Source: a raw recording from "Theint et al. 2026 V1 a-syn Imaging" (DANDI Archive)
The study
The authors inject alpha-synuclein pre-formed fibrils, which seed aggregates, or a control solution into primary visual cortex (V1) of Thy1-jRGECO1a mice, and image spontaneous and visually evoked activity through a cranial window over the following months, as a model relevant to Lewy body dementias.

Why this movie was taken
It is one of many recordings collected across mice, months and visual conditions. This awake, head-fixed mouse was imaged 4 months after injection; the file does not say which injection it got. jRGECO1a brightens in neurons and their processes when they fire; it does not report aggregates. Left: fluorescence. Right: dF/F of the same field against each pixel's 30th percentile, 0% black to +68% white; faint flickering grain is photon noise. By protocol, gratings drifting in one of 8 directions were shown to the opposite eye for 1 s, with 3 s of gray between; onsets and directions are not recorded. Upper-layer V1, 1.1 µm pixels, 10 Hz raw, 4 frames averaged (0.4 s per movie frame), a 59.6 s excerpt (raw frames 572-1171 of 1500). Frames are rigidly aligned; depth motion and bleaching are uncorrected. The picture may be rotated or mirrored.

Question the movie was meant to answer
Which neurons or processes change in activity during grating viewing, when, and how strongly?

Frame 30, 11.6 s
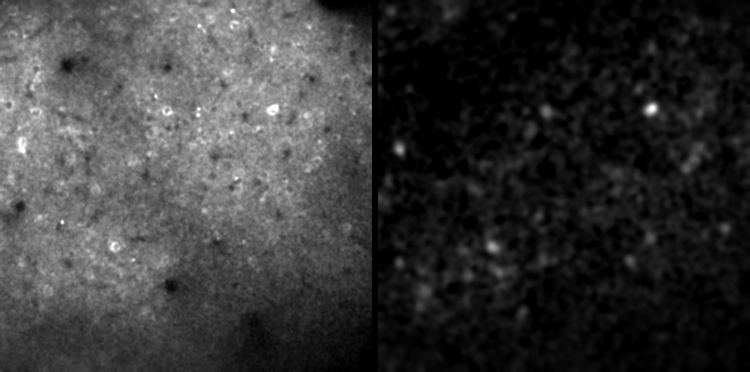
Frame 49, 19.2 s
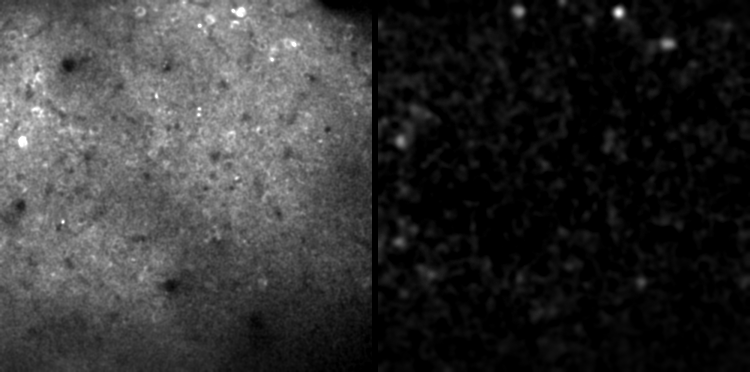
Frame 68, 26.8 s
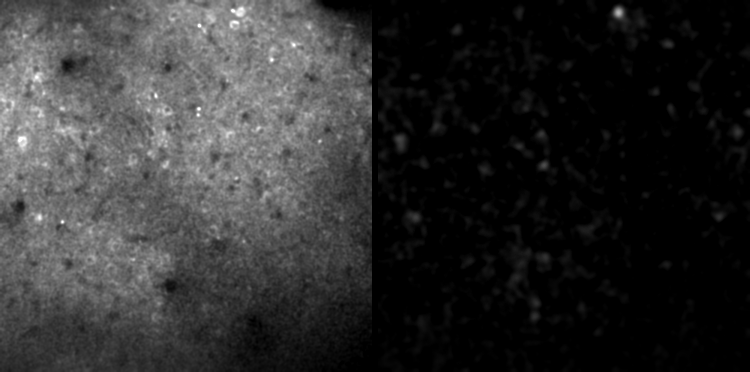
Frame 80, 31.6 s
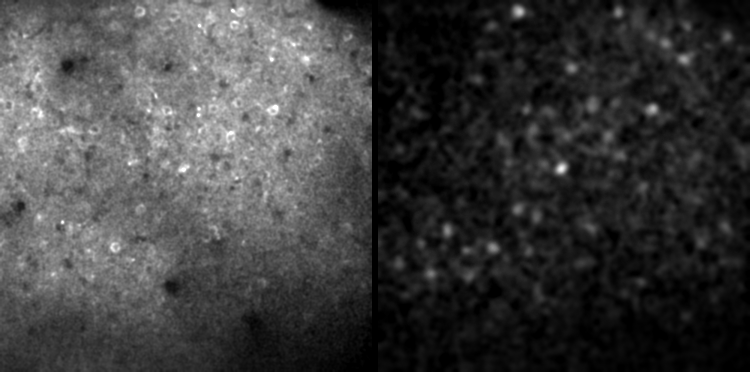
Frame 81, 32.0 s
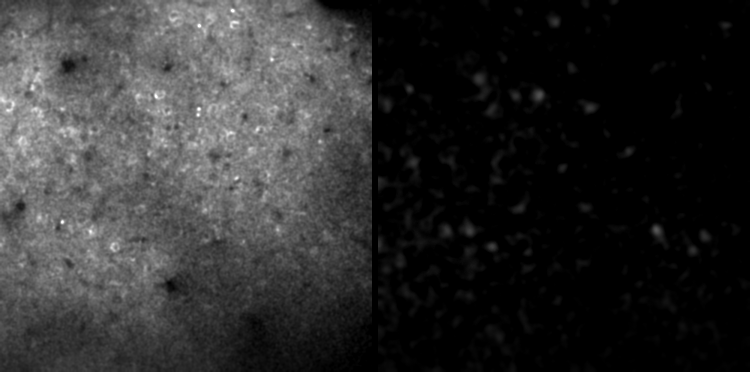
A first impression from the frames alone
A different set of cells takes over at about 16 s and stays visible for about 11 s, starting with the deepest neuropil fall. The lower ring cell is active for most of 3.2-15.6 s and then loses its outline. From 16-18 s another set appears: the soma near the brightest puncta, a side soma outlined in most displayed frames from 18.4 to 27.2 s, and a faint central spot seen repeatedly from 16.8 to 27.2 s, even when the rest is dark at 18.4 s. This looks like a switch between network states lasting several stimulus cycles. A serious alternative is a slow axial shift of a few micrometres that brings one set of somata into focus and takes another out. Both would produce long-lasting rings, and the onset of the change coincides with the roughly 15% neuropil loss. Stable puncta argue against a large shift but not a small one.

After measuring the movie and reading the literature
Eight neurons fire while others fall quiet
For about 12 seconds in an awake mouse's visual cortex, 8 of 153 neurons did most of their firing while about 20 others were unusually quiet, but the fine image texture changed at the same moment, so a small focus shift may contribute and the cause is unknown.

The first reader was right about the pixels. The lower ring cell, active for most of 3-16 s, goes flat at 16 s, and other somata light up and stay intermittently active for about 12 s. An automatic search gives the scale: 8 of 153 cells do at least half of their firing in this window, where about 4 would be expected by chance and none of 500 shuffles gave 8. About 20 cells are unusually quiet, against about 8 expected. The whole population is no less active than chance allows; activity is redistributed. The result depends on the criterion, failing at 40%, and cells that are merely high are not unusually many.

Is this firing or focus? The recruited cells rise and fall separately, two to six times each, with no average correlation. Bright puncta and dark features look much the same in every period. But a stricter test goes the other way. Away from all detected cells, the fine texture steps at 15.6 s, stays altered, and decays through 28-32 s, even in dark pixels that should be inert. The change is small, 3-7% of the structural variance, against tens of percent in the somata. It could be active processes of the recruited cells, or a slight lasting displacement. Such a displacement is unlikely to silence the ring cell and light eight others independently, but it may contribute, and only a z-stack could exclude it.

The neuropil fall is a landmark, not a mechanism. It is over in about 3 s, the first cells start before it, and similar falls at 42 and 46 s bring no takeover.

My leading reading is that the animal moved, changed its arousal or shifted its gaze, and that this redistributed firing and nudged the tissue. Cause and mechanism are untested: running, eye position and grating times are not available. Opposite effects of running on different V1 cells are established (PMC5289925, PMC5030095, PMC11575896), and paired active and silenced groups are known for 1-2 s (PMC11015011). What remains new is the length, seen once.

Grouping of activity into epochs is not special to this movie: two of five others also exceed their shuffles, one of them mouse 693 in darkness, although the balanced on-and-off form is significant only here. The source paper could not be opened, and the treatment is unknown. A network-state switch is possible, but it is neither needed nor shown. The full 150 s with running, pupil and depth records would decide.

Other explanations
1. A small sustained axial shift or tissue deformation makes most of the effect, about 0.2. For: the texture step above, also present in dark pixels (16-19.2 against 19.2-24 s r 0.35; 19.2-24 against 24-28 s r 0.34) after regressing out in-plane shift and blur terms; onset next to a disturbance; slight puncta dimming. Against: pair correlation near zero with 2-6 separate peaks per cell; bright isolated puncta keep amplitude and width, for example 188, 189, 190, 190 and 1.36-1.39 px, and contrast of 81 dark features is 0.242, 0.241, 0.242, 0.243; in-plane epoch means stay within 0.15 px. The texture of 14.4-16 s does not resemble the later one (0.02-0.03). Active dendrites and axons of the recruited cells could also make the texture change; these cannot be separated here.
2. Intrinsic network switch with no behavioural or gaze cause, about 0.05. Not separable without behaviour.
3. Grating order favouring this group, about 0.08. No 4 s repeat in the group (lag 4.0 s, r 0.002), but the 4 s rhythm is weak throughout, so the test is weak; onsets unknown.
4. Chance grouping of bursty cells in a window picked by eye, about 0.1. Against: best-window shuffles. For: about 4 of the 8 are expected by chance, 40% criterion and loose high count not significant.
5. Bleaching, scaling or saturation, about 0.02. Changes reverse and are on the fluorescence panel; clipping only lowers peaks (up to 80% of the side soma's pixels in a frame).
Processing: rigid alignment and 4-frame averaging cannot silence one cell and light another, but averaging blurs onsets to 0.4 s and leaves depth motion. The 59.6 s excerpt of a 150 s recording means that 'otherwise quiet' holds only within it; the epoch may recur outside.

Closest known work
Nearest, PMC11015011 (passages read): awake mouse V1 during gratings, coactive 'onsembles' with silenced 'offsembles', silencing stronger during running. Same: some cells up while others go down. Differs: 1-2 s events tied to stimuli, many mice. What is left as new is only the 12 s length, in one epoch of one movie with members not coactive from moment to moment.
PMC5289925 (passages read): most V1 excitatory cells correlate with locomotion, coefficients -0.30 to 0.81. Same: opposite signs among cells; running was measured there.
PMC5030095 (passages read): 47% of excitatory cells locomotion-responsive during visual stimulation; 10% inhibited by locomotion in darkness.
PMC11575896 (passages read): running raises firing in 69% and lowers it in 10% of mouse V1 units, on slow and fast scales.
PMC8376248 (passages read): ensembles over weeks; different time scale.
PMC7318612 (abstract only): axial motion artefacts in awake imaging.

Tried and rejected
My first report said that the focus had recovered by 24-28 s; whole-field correlation supports that, but difference maps away from cells do not, so the depth rival is raised from 0.06 to 0.2. It also said that no other movie clearly shows an epoch; the 1,000-shuffle test finds two. Its 28% fall of the remaining population used a set chosen on the same window; repeated with that selection in the null it still holds, but the whole population does not fall.
Also rejected: dim neuropil as the cause of the structural dip (equally dim frames at 42.0 and 46.4 s keep 0.822 and 0.817); clean two-state switching (population-vector correlations near zero at 12 s and beyond); spatial clustering (223 µm against 191 µm for random pairs). Stimulus locking: undecided, test too weak. Puncta: several weak ones vary between periods (for example (133,259) 88, 85, 99, 115), and one fit beside the bright soma failed as the soma lit up.

